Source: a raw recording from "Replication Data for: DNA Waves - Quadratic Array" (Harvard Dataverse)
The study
The authors push solutions of purified, stained DNA through a square array of micropillars and film them by widefield fluorescence, varying DNA length, concentration, buffer and pressure. No cells or enzymes are present.

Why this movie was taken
It is one of four recordings that split emission by polarisation. Phage lambda DNA (48.5 kbp, 400 ng/µL) is in 5x TE with beta-mercaptoethanol (inferred 3%). Pressure is changed during recording, 25 to 600 mbar by file name; change times are unknown. Field: mid-array (inferred), 4x. Left and right halves show the same field in two polarisations (+45 and -45 degrees to the array's long axis; which is which is unknown); their difference reports DNA orientation. The channel lies diagonally; flow direction is not recorded. Grey is DNA-bound dye (YOYO-1): brightness roughly follows local DNA amount and illumination. The dark lattice is fixed pillars, pitch about 18 µm; single molecules are not resolved. About 5.33 µm/pixel (inferred); 594 frames, 168.4 ms apart, 0 to 99.86 s. Raw frames were averaged in time bins, blurring fast motion; fewer were stored from 28 s, so noise can rise. Contrast is fixed. The recording was not selected and may be uneventful.

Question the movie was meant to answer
How do DNA distribution and orientation in the array behave over time as driving pressure is changed, and do the two polarisations differ?

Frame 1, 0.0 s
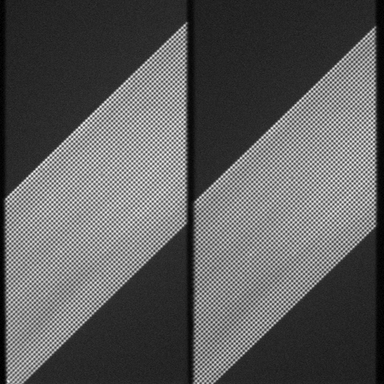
The system is a crowded solution of lambda DNA, which pressure drives through the gaps of a square pillar lattice. Each 48.5 kbp molecule is about 16 µm long when stretched, but at rest it is a coil roughly a micrometre across. At 400 ng/µL, well above the usual estimate for overlap, neighbouring coils interpenetrate and probably entangle. Flow between pillars shears and stretches them, while thermal motion recoils them. When stretching outpaces recoil, the stored tension makes the fluid elastic, and in other work such fluids become unstable and develop waves of DNA concentration and orientation. Raising the pressure tests for that transition. YOYO-1 intercalates with its dipole roughly perpendicular to the helix axis, so DNA tilted toward one diagonal should favour one polarisation.

At this moment DNA fills the gaps across the whole array with no sharp bands or fronts. Broad, faint dimmer patches lie toward the side walls, which could be mild DNA depletion, tilted DNA or uneven illumination. The two polarisations look broadly alike, with slightly different shading near one wall, so there is no strong net tilt toward either diagonal. Alignment along the channel axis would also give equal signals, so this does not show that the coils are relaxed. One frame cannot reveal flow.

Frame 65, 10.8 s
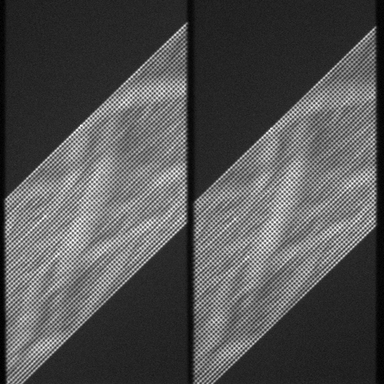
The DNA solution switches from an even, slowly creeping state to a strongly patterned one in about half a second. Until 10.0 s its faint patches drift along the channel in both polarisations, at somewhat under a pillar per second, and weaken. Then three steps follow. Between 10.1 and 10.3 s the whole field dims by about 6 to 7% in both polarisations, with no pattern. By 10.4 s thin dark streaks link pillars along the channel axis, probably DNA-poor wakes. By 10.6 to 10.8 s DNA-rich and DNA-poor bands, several pillars wide, cross the array obliquely everywhere.

A pressure step probably caused this. DNA can hardly leave the whole field in 0.2 s, so the even dimming suggests coils stretching along the flow, which would weaken both polarisations alike. Lambda DNA relaxes in about 1.4 s (PMC10893274), so coils cannot recoil between pillars once flow is fast. In other work, low-DNA zones form between successive pillars, where vortices gather and shed DNA (PMC10893274); the order here, wakes before bands, fits that. No front crosses the field, which favours onset within the array.

Both polarisations share the main bands. The band near the upper wall is stronger in one and the steep central band in the other, so DNA probably tilts oppositely in the two.

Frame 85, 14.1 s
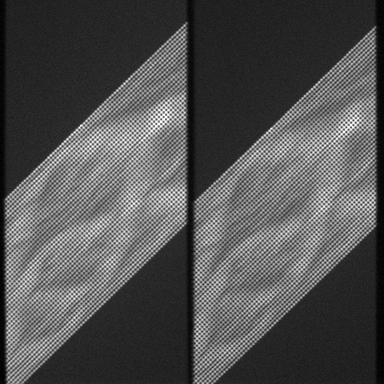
The DNA solution stays unstable, and its bands are carried along the channel while being remade continually. The pattern moves one way at about 33 pillars per second (roughly 0.6 mm/s), yet keeps only about half its likeness after half a second and little after one. DNA-rich bands now lean to both sides of the channel axis, cross or merge, and enclose DNA-poor, lens-shaped regions many pillars wide. A dense DNA patch present from about 13.0 s shifts along the channel between 13.6 and 14.1 s, with a neighbouring band moving the same way.

Such persistent renewal fits an elastic instability: stretched, probably entangled coils pull on the flow, which gathers and stretches DNA again. The field stays about a tenth dimmer than before onset, consistent with depleted wakes and with coils stretched along the flow.

The polarisations share most bands, supporting concentration differences. Yet bands leaning one way tend to be stronger in one polarisation, and those leaning the other way in the other, also at 12.5 and 14.1 s. This suggests DNA tilts oppositely in the two families. In other work these waves combine higher concentration, DNA extension and synchronised orientation (PMC10893274).

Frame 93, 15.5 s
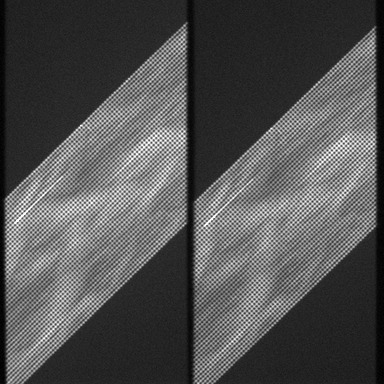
The DNA solution continues to carry its pattern along the channel. From about 14.7 s a bent, DNA-rich band can be followed for roughly 0.8 s, moving steadily past many pillars while it broadens and gains branches, and the dense patch ahead of it moves the same way. The change in shape on the way suggests that DNA is still being gathered and stretched inside the array, even if bands first form upstream.

At 15.3 s a very bright object enters at the trailing edge of the field, and by 15.5 s it draws a thin line along one lane between pillars. It is probably a DNA clump or stained particle smeared by exposure, since the line begins about where the object was last seen. It covers ground about three times faster than the band, hinting that DNA-rich bands travel as waves slower than the local fluid, though one lane is weak evidence.

Flatter bands remain somewhat stronger in one polarisation, supporting local DNA tilt.

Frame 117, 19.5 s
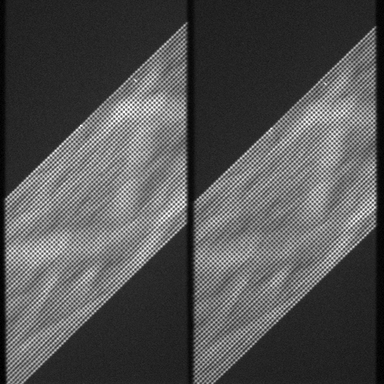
The DNA solution still carries its pattern along the channel, and the bright object reveals flow inside it. From 15.5 s the object runs straight along a lane at more than 100 pillars per second; in the next interval, within a DNA-rich band, it covers about half the distance and zigzags sideways between lanes, then runs straight again and leaves by about 16 s. Fluid in that band thus probably moves more slowly and crosses lanes. In other work, flow inside such waves also departs from the bulk direction (PMC10603618).

One flat, oblique band enters at the trailing end by about 16.8 s and can be followed without a break to the far part of the field near the upper wall at 19.5 s. Its order persists while its length, branches and neighbours change, as in a travelling wave that is continually reshaped. Oblique bands of two opposite leans repeatedly meet and enclose DNA-poor regions, clearest at 18.9 s. Probably elastic tension sustains both.

The flat bands are stronger in one polarisation and the steep ones about as much in the other, which strengthens the case for opposite DNA tilts alongside real concentration differences. The pattern neither fades nor changes abruptly, so nothing here marks another pressure change.

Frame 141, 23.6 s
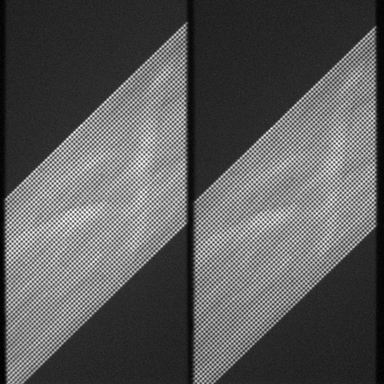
The DNA solution is calming: from about 20 s its pattern slows from some 30 to 9 pillars per second by 23.6 s, and the banded state decays toward an even one. A steep DNA-rich band spanning much of the channel enters at the trailing end by 20.2 s and travels the usual way, but its advance per interval falls to less than half by 22.9 s. The dark streaks linking pillars are gone by about 22 s, crossing bands fade, and the whole field brightens in both polarisations. Probably the driving pressure was lowered and the flow is running down over seconds.

At 9 pillars per second a coil passes a pillar in about a tenth of a second, far less than its relaxation time, so the waves are lost while coils still cannot recoil fully between pillars. The instability therefore seems to need flow well above the speed at which stretching first outpaces recoil, as in related arrays (PMC10603618).

Even solution arriving from upstream explains part of the clearing, but the steep band also fades while in view. Diffusion is too slow to erase bands this wide, so flow, partial recoil or loss of alignment must contribute; some of the earlier contrast may thus have been DNA stretching. The remaining steep and flat bands look similar in both polarisations, suggesting that local tilt has weakened.

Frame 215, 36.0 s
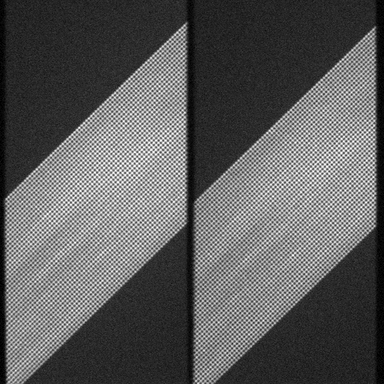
The DNA solution finishes calming, nearly stops, and then flows slowly again. By 25.6 s the steep band and the crossing bands are gone, leaving faint DNA-rich and DNA-poor streaks closer to the channel axis. Their drift falls from about 5 pillars per second around 25 s to under half a pillar per second between 27 and 30 s. From about 30 s they move on in the usual direction at nearly a pillar per second, and no travelling band appears. A second, smaller pressure change near 30 s would explain this, although a driving system settling after the first change could too.

Brightness follows the flow: it climbs until about 29 s as flow runs down, then drops by about 1% when flow resumes, equally in both polarisations. Coils probably lie more relaxed when flow almost stops and align slightly again when it restarts.

The streaks are probably leftover concentration differences drawn out along the flow. Coils this large would need hours to diffuse across such widths, so weak streaks long outlast the instability. The dim streaks appear in both polarisations, supporting real DNA depletion, but are somewhat clearer in one, so slight residual tilt or a difference in optical shading remains possible.

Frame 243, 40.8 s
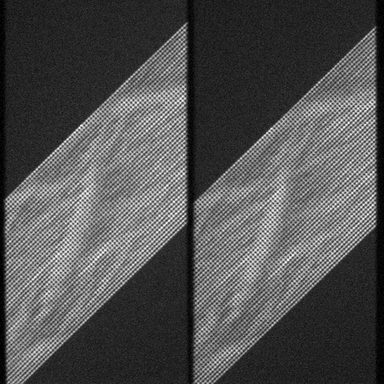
The DNA solution becomes unstable again, through the same steps and at the same pace as before. Until 40.1 s the weak streaks drift slowly. By 40.3 s the whole field dims by about 6% in both polarisations, by 40.4 to 40.6 s dark streaks link pillars, and by 40.8 s a steep DNA-rich band and flatter bands cover the field. Probably pressure was stepped up. The even dimming before any pattern suggests coils stretching along the flow first, and bands appearing everywhere within about 0.3 s, with no front, favour onset within the array.

The first bands form almost where they did at 10.8 s, including the flat band meeting the upper wall and the steep central one. This likeness is greater than between unrelated moments and fades within about a second. Fixed features of the array or its walls probably seed the pattern, before renewal makes it irregular.

Outside the steep band, dark streaks join successive pillars, as if DNA were confined to lanes with depleted wakes. Inside it, pillars stay separate dark spots, so DNA fills the gaps between them, perhaps where flow is slower or crosses lanes. The steep band is clearly stronger in one polarisation, while flat bands barely differ yet, so DNA tilt is already marked in the steep band.

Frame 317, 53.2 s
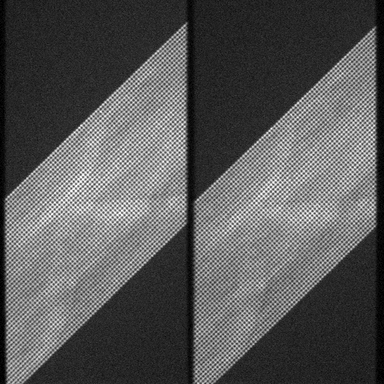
The DNA solution keeps its second unstable state for about ten seconds, then begins calming near 50 s. Until then steep and flat DNA-rich bands travel the usual way at about 33 pillars per second, keep changing, join at angles and enclose DNA-poor regions, as in the first episode. Their speed then falls to about 24 pillars per second by 50.5 s and 10 by 53.2 s. Probably pressure was lowered and the flow is running down, so elastic tension stops feeding the waves.

By 53.2 s the dark streaks linking pillars are almost gone across the field and the gaps look fuller and brighter, while broad, faint bands remain. Wakes only micrometres wide thus refill before bands many pillars wide even out. Diffusion of crowded coils seems slow for this, so recoil and the remaining flow probably help; loss of alignment may also raise brightness.

Flat bands are again stronger in one polarisation and steep ones in the other, by similar amounts and clearest from 41.1 to 49.0 s. Opposite DNA tilts thus recur alongside real concentration differences. By 53.2 s the two families hardly differ, so tilt fades with the slowing flow.

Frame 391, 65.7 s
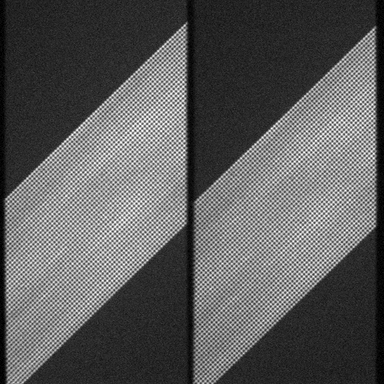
The DNA solution completes its second calming, nearly stops, and then creeps on. The crossing bands are gone by 55.2 s, and no new band forms over the next ten seconds. Soft DNA-rich patches and faint streaks remain, and their drift along the channel falls from about 6 pillars per second near 55 s to half a pillar per second between 57 and 60 s. From about 60 s they move steadily in the usual direction at a little over a pillar per second. This repeats the first decay, including the revival of slow flow ten seconds after calming began, so the driving pressure is probably changed in a regular cycle.

The pillars remain separate dark spots without dark streaks between them, so DNA stays filled in around them. Brightness climbs until about 59.6 s and then dips by about 1% as flow resumes, equally in both polarisations, as if coils relax when flow almost stops and align slightly once it restarts.

Bands lost within a few seconds, beside weak patches lasting far longer, fit washout or loss of stretching, followed by leftover concentration differences that diffusion cannot erase. The dim strip by the upper wall returns, again clearer in one polarisation; slight DNA tilt, wall depletion or uneven illumination could contribute.

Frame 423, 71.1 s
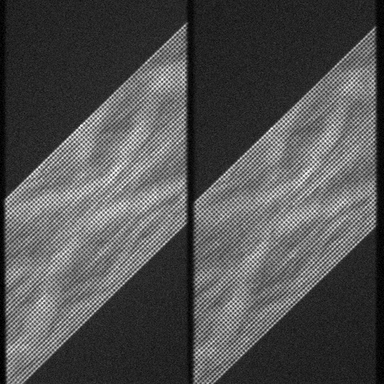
The DNA solution becomes unstable a third time, again within about half a second of a quiet, creeping state. Until 70.1 s its weak DNA-rich patches drift along the channel at a little over a pillar per second. Between 70.2 and 70.4 s the whole field dims by about 8% in both polarisations with little pattern, by 70.6 s dark streaks link pillars along the channel axis, and by 70.7 to 71.1 s DNA-rich bands of both leans join into a branched network around DNA-poor, lens-shaped regions. A further pressure step, about thirty seconds after the last, is the probable cause. Bands appear throughout the field with no front, so onset within the array is likely.

The first bands, at 70.7 to 70.9 s, again resemble those of the earlier onsets, with a flat band meeting the upper wall and a steep one in the centre. Fixed features of the array or its walls therefore probably seed the pattern each time, and the repeated leans suggest that the lattice and flow select these directions.

By 71.1 s flat bands are stronger in one polarisation and steep ones in the other. Opposite DNA tilts thus probably accompany real concentration differences, as in the earlier episodes.

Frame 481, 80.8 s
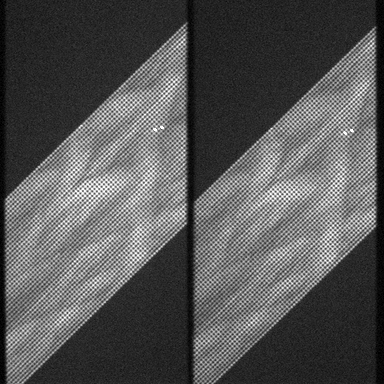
The DNA solution sustains its third unstable state for nearly ten seconds, with bands travelling the usual way at about 33 pillars per second until their speed starts to fall in the last half-second. Steep and flat DNA-rich bands are rearranged continually: a steep band links two flat ones across the channel at 75.9 s, and by 79.1 s bands enclose a broad DNA-poor region. Pressure is probably still high for most of this time, so elastic tension keeps reshaping the flow.

A very bright clump or particle shows that objects can be held against fast flow. It enters at the trailing edge at 79.1 s, stays at one place from about 79.6 to 80.2 s, then runs far down the channel and reaches another place by 80.8 s. While it moves it appears as a pair, and while it rests as a single spot, so the pair is probably one object sampled twice. In motion it covers nearly 90 pillars per second, close to three times the band speed, which supports bands travelling as waves slower than the local fluid. Pillars, or stagnant zones beside them, probably catch it.

Flat bands remain stronger in one polarisation and steep ones are as strong or stronger in the other, most clearly at 75.9 s. Opposite DNA tilts thus persist alongside shared concentration differences.

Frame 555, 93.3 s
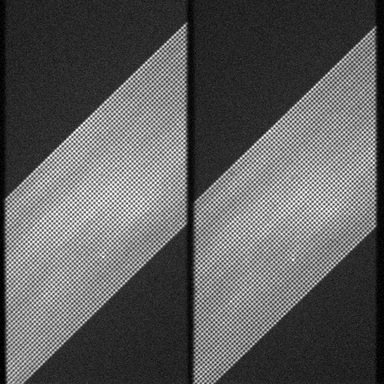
The DNA solution calms for the third time. Band speed falls from 26 pillars per second at 80.8 s to about 12 at 82.9 s and 6 at 85 s, while the dark streaks and crossing bands weaken sharply. A few oblique bands and a broad DNA-rich patch entering at the trailing end remain. By 85.0 s the bands are nearly gone and pillars are separate dark spots, so DNA fills their wakes. Pressure was probably lowered again.

The solution then nearly stops, with the patch moving at under half a pillar per second between 87 and 90 s, and from about 90 s it moves on at roughly one. This is the third such revival of slow flow, about ten seconds after calming begins.

Two clumps are held while fluid passes. The very bright one rests until 81.8 s and leaves the field by about 82.3 s. A smaller one is fixed from about 84.5 s, when the patch beside it still moves several pillars per second, through the near-stop, and moves off at about 91 s after flow revives. It was probably caught by a pillar and freed by the renewed flow.

The patch appears in both polarisations, favouring leftover concentration differences. The dim strip near the upper wall returns, slightly clearer in one, so residual tilt remains possible.

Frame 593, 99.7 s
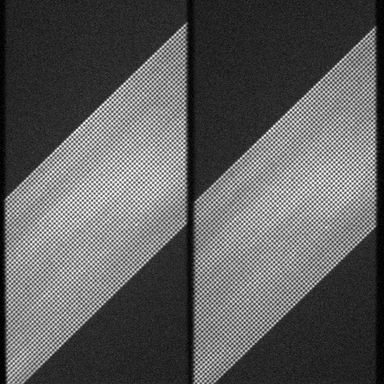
The DNA solution ends the recording calm but still flowing slowly. The small bright clump advances almost parallel to the channel axis at a steady two or so pillars per second (about 0.04 mm/s) from 93.3 to 99.7 s. The DNA-rich patch shifts the same way but a little over half as fast, at about 1.2 pillars per second, as weaker solution follows it. The clump probably rides near the fast centre of a lane, while the patch reports DNA averaged over the channel depth and the slow fluid beside pillars.

Molecules moving at the clump's speed would pass a pillar about every half second, less than the relaxation time of about 1.4 s reported for lambda DNA (PMC10893274). Coils therefore probably do not recoil fully between pillars, yet no crossing bands form and dark streaks do not link pillars. Stretching alone is thus not enough; tension at this pace presumably stays below what sustains the waves. Flow mostly carries leftover concentration differences away.

The patch moves similarly in both polarisations, supporting real DNA enrichment. The dim strip near the upper wall persists, somewhat clearer in one polarisation; being parallel to flow, it could look still while fluid passes, and residual DNA tilt or uneven optics remain possible.

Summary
Crowded lambda DNA coils, probably entangled, are pushed between pillars, where flow stretches them and thermal motion recoils them. When stored tension grows large enough it can destabilise the flow and gather DNA into moving waves, which is the likeliest reading here and matches other work on square pillar arrays (PMC10893274).

The solution runs through a cycle of about thirty seconds. It creeps slowly for ten seconds, breaks into bands near 10, 40 and 70 s, and begins calming near 20, 50 and 80 s. Flow then runs down over several seconds, nearly stops around 27 to 30, 57 to 60 and 87 to 90 s, and revives to roughly one pillar per second near 30, 60 and 90 s.

Each onset has the same order within about half a second: the whole field dims evenly, dark wakes link pillars, and then DNA-rich bands of two opposite leans appear everywhere. The bands travel one way at about 33 pillars per second while being reshaped, and enclose DNA-poor regions. As flow slows, wakes refill, bands fade and weak DNA-rich and DNA-poor patches are left drifting.

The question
The movie answers partly. DNA distribution clearly switches between nearly even (0.0, 36.0, 65.7, 99.7 s) and banded (15.5, 40.8, 71.1 s), reversibly and three times. The regular timing makes pressure steps the probable cause, but with no pressure trace the frames cannot assign pressures or give a threshold. Waves were absent at one or two pillars per second, although lambda DNA relaxes too slowly (about 1.4 s) to recoil fully between pillars at that pace, so the threshold probably lies well above the speed at which stretching begins.

The polarisations share the main bands, supporting real concentration differences. They differ modestly but consistently: flat bands are stronger in one and steep bands about as much in the other through all three episodes (10.8, 19.5, 45.0, 71.1 s), and the difference fades as flow slows. This suggests local, opposite DNA tilts, though orientation is not measured directly. The even dimming in both at each onset also suggests stretching along the channel axis, which their difference cannot show.

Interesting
First, the opening bands of the three episodes resemble one another in place and shape, more than unrelated moments do, and appear with no front. Onset probably occurs throughout the array, seeded by fixed features of the pillars or walls, before renewal makes the pattern irregular. Moderate confidence; test with a logged pressure trace, faster frames and a second device.

Second, the field dims by 6 to 8% in both polarisations before wakes or bands form, and brightens slowly as flow runs down. Coils probably stretch first, wakes then empty and bands follow. The order is secure, the mechanism less so; test with sparse, differently labelled DNA to measure stretching, and with a dye insensitive to DNA orientation to measure concentration.

Third, two bright objects moved about three times faster than the bands, and one zigzagged across lanes inside a DNA-rich band. Bands may be waves slower than the local fluid, with slower, cross-lane flow inside them. Two clumps also stayed fixed while solution moved past, so pillars can probably trap DNA aggregates. Low to moderate confidence, since few objects were seen and their identity is unknown; test with tracer beads, and with nuclease treatment of the clumps.

